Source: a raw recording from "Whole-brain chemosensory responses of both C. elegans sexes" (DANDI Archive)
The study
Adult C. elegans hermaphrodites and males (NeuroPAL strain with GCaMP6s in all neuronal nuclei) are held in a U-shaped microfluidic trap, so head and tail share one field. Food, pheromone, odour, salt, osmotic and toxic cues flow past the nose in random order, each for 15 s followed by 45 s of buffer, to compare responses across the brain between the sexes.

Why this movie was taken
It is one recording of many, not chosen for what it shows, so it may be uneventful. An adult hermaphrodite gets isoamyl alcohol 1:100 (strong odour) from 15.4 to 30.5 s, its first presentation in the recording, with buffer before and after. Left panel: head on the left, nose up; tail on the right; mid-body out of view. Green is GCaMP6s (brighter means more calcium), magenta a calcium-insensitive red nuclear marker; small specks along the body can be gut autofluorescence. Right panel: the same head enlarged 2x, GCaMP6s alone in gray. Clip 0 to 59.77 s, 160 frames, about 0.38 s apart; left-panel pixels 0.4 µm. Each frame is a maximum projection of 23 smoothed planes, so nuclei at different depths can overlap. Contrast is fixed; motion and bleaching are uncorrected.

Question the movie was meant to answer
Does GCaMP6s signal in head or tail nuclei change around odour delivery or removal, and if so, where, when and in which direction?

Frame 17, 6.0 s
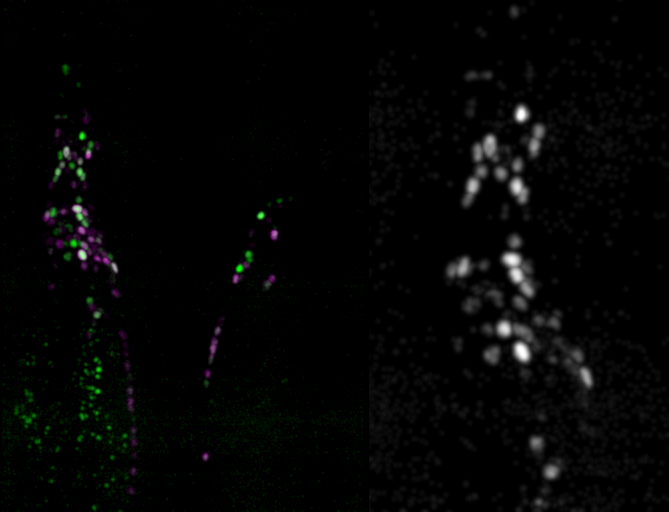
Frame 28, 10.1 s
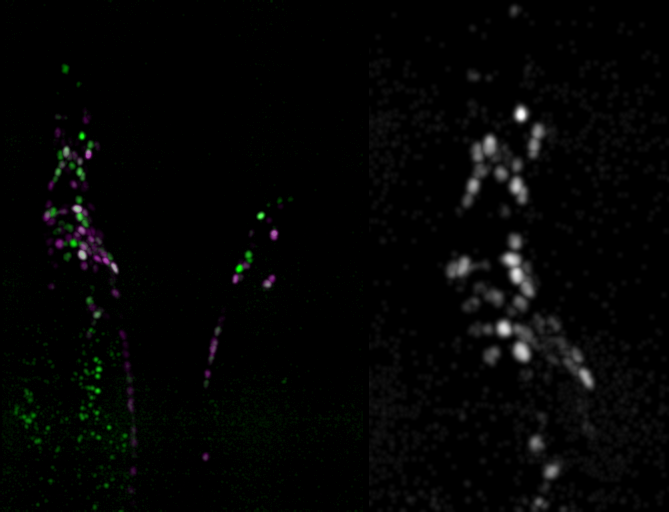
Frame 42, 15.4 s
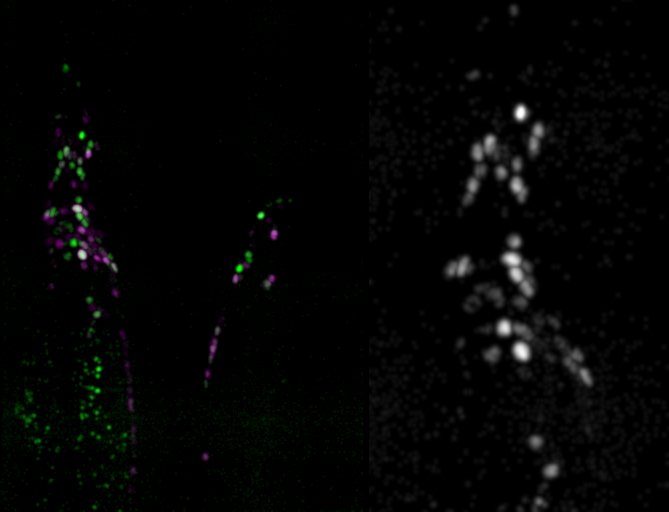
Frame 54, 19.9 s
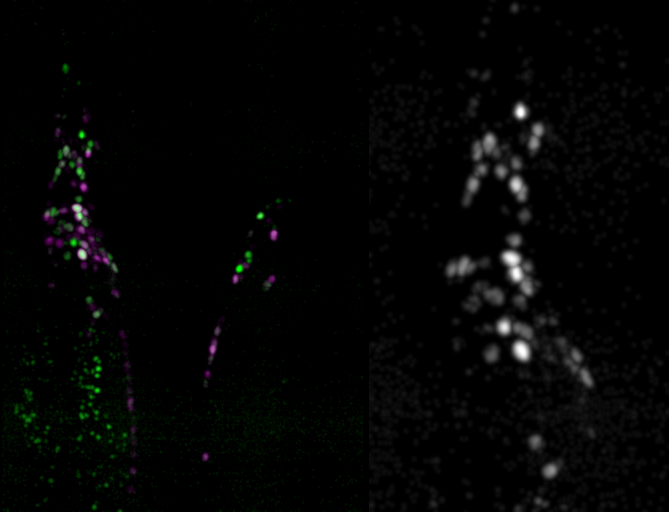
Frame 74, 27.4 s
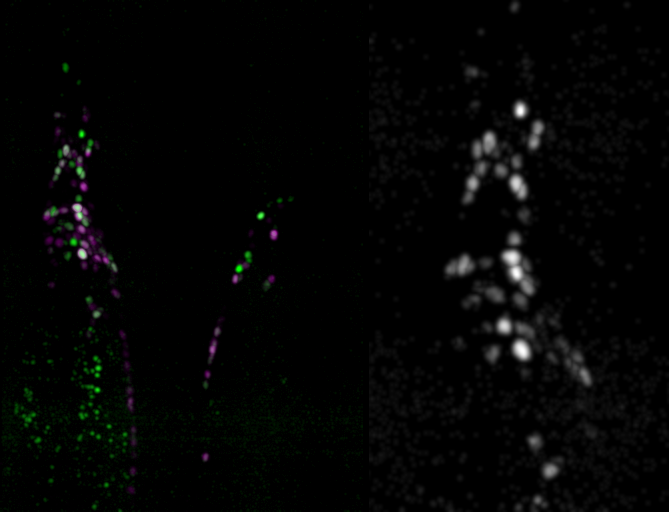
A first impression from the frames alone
A ventral neuron marks the switch between network states and not either state. Seen: it rises twice, peaking near 8 to 10 s and near 36.5 s, each time as the first opposed group of neurons falls, and then declines while the second state continues to build and persist. It ends low although the second state is still high, so it follows neither group. Only its second rise comes near an odour event. Established: in other worms, the end of a reversal is accompanied by transient activity in turn-related neurons. Inference: if the first group is the reversal group, this cell may be a turn or transition neuron, with a restrained body showing no turn.

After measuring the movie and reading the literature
Ventral neuron brightens at two brain-state switches
In one restrained worm, a neuron at the back of the head's ventral row and a dimmer partner brightened twice, around both drops of a brain-wide activity state, and faded afterwards, much like published turn-related neurons, but two events in one worm cannot show that it marks the switch.

The tests that would decide the claim could not be run: neuron identity, and alignment to every state change in the recording, of which this clip is 160 of 4,981 volumes. The attempt to find the same cell in other worms gave no convincing repeat (0 of 5, with one weak candidate).

What was seen is sound. A nucleus at the rear of the ventral file brightens twice, peaking at 8-10 s and about 36 s, and ends low. In magenta both peaks reach 0.51 from about 0.2, against noise of 0.01. A dimmer nucleus further forward does the same about 3 s earlier. These are 2 of 73 nuclei, 39 active, with this pattern. Both peaks have the same centre and shape, the nucleus stays put and a neighbour barely changes. Maximum projection could hide a second cell directly above or below, and the three-dimensional data are not available, but bleaching, drift or focus would not give two full cycles while neighbours rise or stay flat. Averaging was limited to smoothing over a few frames.

The movie's labels mislead in one respect. The magenta marker called calcium-insensitive follows green in active nuclei in 6 of 6 movies. It cannot serve as a motion control.

The claim that this cell marks the switch is only partly supported. In 2 of 2 falls of the bright first group the transient overlaps the fall, and it decays while the second group climbs. Against it, the rise starts about 4 s and 1 s before the group falls, the first switch is partial and reverses, and a small bump near 26 s accompanies no fall. Two events cannot separate a transition signal from a slowly fluctuating motor neuron. Odour is not required, since an equal first peak came in plain buffer; whether removal triggered the second switch is untested.

In one other worm (rec_16066948) a dim nucleus near the predicted position peaks at a fall, but it also brightens without one, and 10 of 26 active nuclei pass the same test there. Two further movies gave passes only elsewhere, and two were not testable.

The best explanation is ordinary. The nearest paper opened, PMC7014571, reports SMDV and the motor neuron VB01 peaking together in immobilised worms and SMD peaking at reverse-to-forward transitions. VB01 lies near the start of the nerve cord and SMDV further forward (established anatomy), which would fit this pair. Identity, the reversal label for the first group, and any link to turning remain inference. What is left as new is a single further example in one worm. The source paper could not be found or read.

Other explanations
1. Intrinsically fluctuating motor neuron (B-class or SMD oscillator) whose peaks coincide with two switches by chance. For: n = 2; rise precedes falls; small bump at 26 s; PMC7014571 reports rhythmic or spike-like activity. Against: little activity through the stable periods at 20-29 and 45-60 s. About 0.2.

2. Late-reversal neuron (SAAV- or AIB-like) rather than a switch cell. For: onset 4 s and 1 s before the falls. Against: it outlasts the group's half-fall (half-fall 14.7 and 40.2 s against 7.5 and 34.6 s) and does not ramp through 16-29 s. About 0.1.

3. Odour removal. For: second onset 0.3 s after removal. Against: an equal first peak in buffer, before odour. About 0.07 as sole cause; removal may have triggered the second switch (one trial, untestable). Nucleus (479, 287), rising only after removal, is the better off-response.

4. Artefact of focus, motion, overlap or bleaching. Against: stable centroid, near-flat neighbour, same-centred difference images at both peaks, opposed changes nearby. Stacked nuclei at one x-y position cannot be excluded from a projection. About 0.03.

5. RIS or another stop neuron (PMC6736843). Possible identity within the turn/transition total; about 0.08.

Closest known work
Nearest: PMC7014571 (opened at keyword passages). Same: immobilised worms with whole-nervous-system imaging; SMDV, RMEV and VB01 peak together; SMD peaks at reverse-to-forward transitions; VB01 has spike-like transients. Differs: identified cells, no odour; the transition-locked result is for SMD in moving animals. Left as new: only one more instance, in an unidentified posterior ventral pair.

PMC13246447 (opened): turn neurons SMDV, RMDV, RIV active in order around reversal end, SAAV before, SIAV at run start with decay; moving, identified cells.

PMC13661047 (opened): restrained worms, stimuli at the nose, SMDD/SMDV clusters faster than the opposed AVA/RME pair; bacterial stimulus.

PMC7338056 (opened): RIV in the reversal-turn sequence; escape behaviour.

PMC8570696 (opened): lists AIB, RIB and RIV as active in omega turns that typically follow reversals.

PMC6736843 (opened): RIS stop neuron, a rival identity.

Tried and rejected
- Magenta as a motion reference: rejected, it shows the same dynamics; used as a second readout instead.
- The dim nuclei immediately ahead, (571, 367) and (577, 355), as partner: rejected; little modulation.
- Landmark position matching: predicted points fell outside the visible file in several movies, so absence is weak evidence.
- Correction: my first draft called the ventral nuclei of rec_16066948 late, flat or noise. Nucleus 54 is neither; it is now reported as a weak candidate.
- Correction: nuclei 50 and 55 of rec_16066942 and 41 and 25 of rec_16066965 correlate with falls but fail the uniform test, which counts extra falls at 41.7 s and 30.8 s; they are not counted as repeats.
- rec_16066956: landmark nuclei clipped and first reference group wrong; not scored.

